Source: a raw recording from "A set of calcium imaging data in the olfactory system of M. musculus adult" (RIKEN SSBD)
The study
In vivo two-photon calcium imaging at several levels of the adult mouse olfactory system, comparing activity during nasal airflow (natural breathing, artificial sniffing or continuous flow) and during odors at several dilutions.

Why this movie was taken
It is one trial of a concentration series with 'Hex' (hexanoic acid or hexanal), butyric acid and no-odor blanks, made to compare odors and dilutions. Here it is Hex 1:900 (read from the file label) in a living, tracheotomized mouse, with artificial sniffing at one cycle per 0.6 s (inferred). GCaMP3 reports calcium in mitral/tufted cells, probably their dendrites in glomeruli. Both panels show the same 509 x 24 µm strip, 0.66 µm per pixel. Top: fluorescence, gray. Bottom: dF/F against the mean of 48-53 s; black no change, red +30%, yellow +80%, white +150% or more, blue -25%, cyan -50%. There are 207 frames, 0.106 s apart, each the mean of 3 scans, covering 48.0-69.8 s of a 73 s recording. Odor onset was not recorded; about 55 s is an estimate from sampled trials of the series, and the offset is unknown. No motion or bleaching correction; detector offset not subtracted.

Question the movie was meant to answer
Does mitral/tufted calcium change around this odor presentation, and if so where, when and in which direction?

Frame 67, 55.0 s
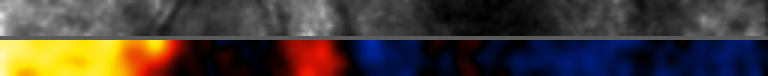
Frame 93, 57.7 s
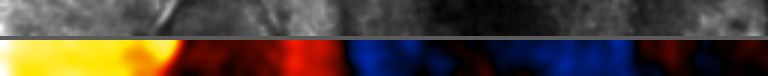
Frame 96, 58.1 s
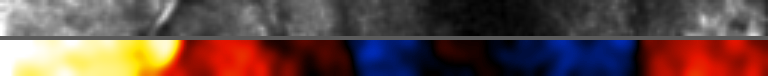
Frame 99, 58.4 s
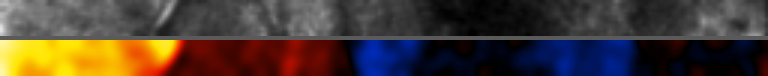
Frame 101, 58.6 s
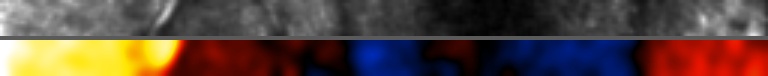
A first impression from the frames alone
One glomerulus-sized patch goes through excitation, fast collapse, a post-odor dip and a seconds-long rebound. Seen: calcium in these mitral/tufted tufts peaks near +130% at 55.4 s and falls to about +25% by 57.7 s while the near-end tufts are still far above baseline. It then sits 10-15% below its mean at 61.7-62.7 s. By 64.2 s it is rebounding, with crests of +20-27% (largest at 65.4 s) that fade by about 69.3 s. The dip begins as the near-end bursts fail, about 4 s after this patch's own strong response ended, so slow GCaMP3 decay cannot produce it. Known: receptor neurons adapt, and periglomerular inhibition and afterhyperpolarization can act after odor. Inference: the rebound may be a sensitized response to plain airflow, because it still pulses with the sniff, or disinhibition after inhibition wanes. The sequence could form a glomerulus-specific trace of a past odor. The notes report no such late rise in the no-odor trial, but this is one trial.

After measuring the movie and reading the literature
Odor patch goes quiet, then rebounds after odor
In one mouse, a patch of smell-processing nerve branches that fired strongly to an odor dipped below its resting level when the odor apparently ended and about two seconds later became more active than before; this happened in all four odor trials opened (only weakly at the lowest dose) and not in the one no-odor trial.

What causes this sequence is untested: there are no receptor-axon data, no odor trace, and one trial per condition, probably in one mouse.

What is seen is firm. Under artificial sniffing, a roughly 36 µm mitral/tufted patch responds to Hex 1:900 with a large transient and collapses to weak, phase-shifted pulsing. At about 61.6 s, when the whole strip changes together, it falls 15% below baseline for two seconds while its neighbours rise. From 64.2 s it is 19% above baseline and fades over five seconds. Same-length baseline windows stay within about 3%. Averaging, motion, and display offset do not account for it.

It repeats. Relative to neighbours, dip and rebound occur in 4 of 4 odor trials and 0 of 1 blank, with the rebound at Hex 1:8100 weak (+6.2 against +2.9 in the blank). The Hex rebound is ordered by dose over three single trials (+27.5, +14.8, +6.2). Butyric acid 1:300 gives the largest (+46.1), still growing when the excerpt ends. Patch A rebounds in 2 of 4 odor trials, those in which its odor response had largely collapsed.

The dip is also a loss of sniff rhythm in 3 of 4 odor trials; in Hex 1:100 the amplitude stays within the baseline range. Since neighbours D and E keep their rhythm in all Hex trials, airflow is still arriving. I therefore favour adaptation or silencing of this glomerulus's input, then recovery with overshoot. Receptor neurons lacking OMP fall silent for seconds after strong drive, and glomerular habituation has been attributed to the periphery.

Several results go against the attractive version, an enhanced response to plain airflow. The rebound does not keep the airflow phase: B is late by 23-48 ms in 8 of 9 Hex windows, A is early after Hex 1:100, and both are early by 124-187 ms after butyric acid. Rhythm loss does not predict rebound: A after Hex 1:8100 and E after butyric acid lose it and never rebound. Dip depth does not follow dose. Lingering odor is thus a serious rival, and for butyric acid the better one, since patch F stays active long after offset. Patch A's silence after Hex 1:900 argues against lingering Hex, but not decisively.

The likely source paper could not be read. Off responses and post-inhibitory rebound are known. I found no report of excitation, dip and dose-ordered sniff-locked rebound in one glomerulus, in a limited search. Decisive tests: a residual-odor trace, airflow off/on during the rebound, and receptor-axon imaging.

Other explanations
1. Residual odor in tubing or mucus re-exciting receptors as they recover, about 35%. For: rebound phase shifts; dose order; patch F stays active after butyric offset (+124% at 61.7-62.8 s, +43% at 67-69.8 s); blank evokes a small response at B's edge, hinting at line contamination. Against: strongly Hex-sensitive patch A shows no comparable late rise after 1:900 (+5.4) or 1:8100 (-8.0), a check. That is not decisive, since B may have higher affinity. For butyric acid this is the more likely account.
2. Inhibition outlasting odor, then disinhibition or rebound firing, about 15%. For: known for bulb neurons; D/E rise at offset after suppression. Against: D/E rise at once, B after about 2 s; it does not by itself predict dose order. May combine with the others.
3. Artefact, below 5%. The excerpt is a 3-scan mean with vertical averaging: 9.4 Hz sampling of a 1.67 Hz rhythm cannot create the sequence, and the same processing gives none in the blank. Offset and gamma change size only. The excerpt ends at 69.8 s, so the end of the butyric rebound is unseen. Valve-time changes exist in the blank (E -21%, F +13% at 59-61.2 s), so suppression in E during odor is partly not odor.

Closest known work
Nearest opened: PMC3578271 (passages): juxtaglomerular OFF responses, and inhibited cells that rebound after odor. Same: post-odor rise above baseline. Differs: other cells; rebound follows inhibition, not excitation then dip.
PMC7198493 (opened): OMP-knockout receptor neurons fire, fall silent for about 4.7 s after a mechanical puff, and return to basal. Same: burst, silence of seconds, return. Differs: receptor neurons, mostly not in controls, no overshoot.
PMC4585128 (opened): 30-s odor reduces later glomerular responses for minutes, attributed to the periphery; no rebound.
PMC6397952 (opened): mitral/tufted responses to concentration decrements on a single-sniff scale.
PMC8059884 (opened): glutamate signals returning slowly after odor; no dip then rebound in matched passages.
PMC13116878 (opened): airflow drives basal glomerular activity.
PMC3610170 (opened): offset changes from sniff bursts; sniffing here is artificial.
PMC4672005 and PMC5890244 (opened): matched passages only define inhalation offset.
PMC11908152, PMC8474650, PMC4219419 (opened): search words not matched.
Odor 'afterimage' work (Patterson, Lagier and Carleton 2013) is recalled only; not found.
Left as new: excitation, then below-baseline dip with rhythm loss (3 of 4), then a dose-ordered sniff-locked rebound in mitral/tufted glomerular signal.

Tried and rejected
Motion, duplicate frames, global brightness change, black-level offset: rejected as causes. Slow indicator decay alone: cannot give a value below baseline and then a rise. 'Dip starts 4 s after own response ended': rejected. Dip depth scaling with dose: not seen (-7.0, -15.0, -17.7 from strongest to weakest Hex). Rhythm loss in every odor trial: rejected, 3 of 4. Rhythm loss predicts rebound: rejected (A at 1:8100 and E in butyric lose it without rebound). Rebound at plain airflow phase: rejected. Patch-unique rebound: rejected, A does it in 2 of 4 trials.

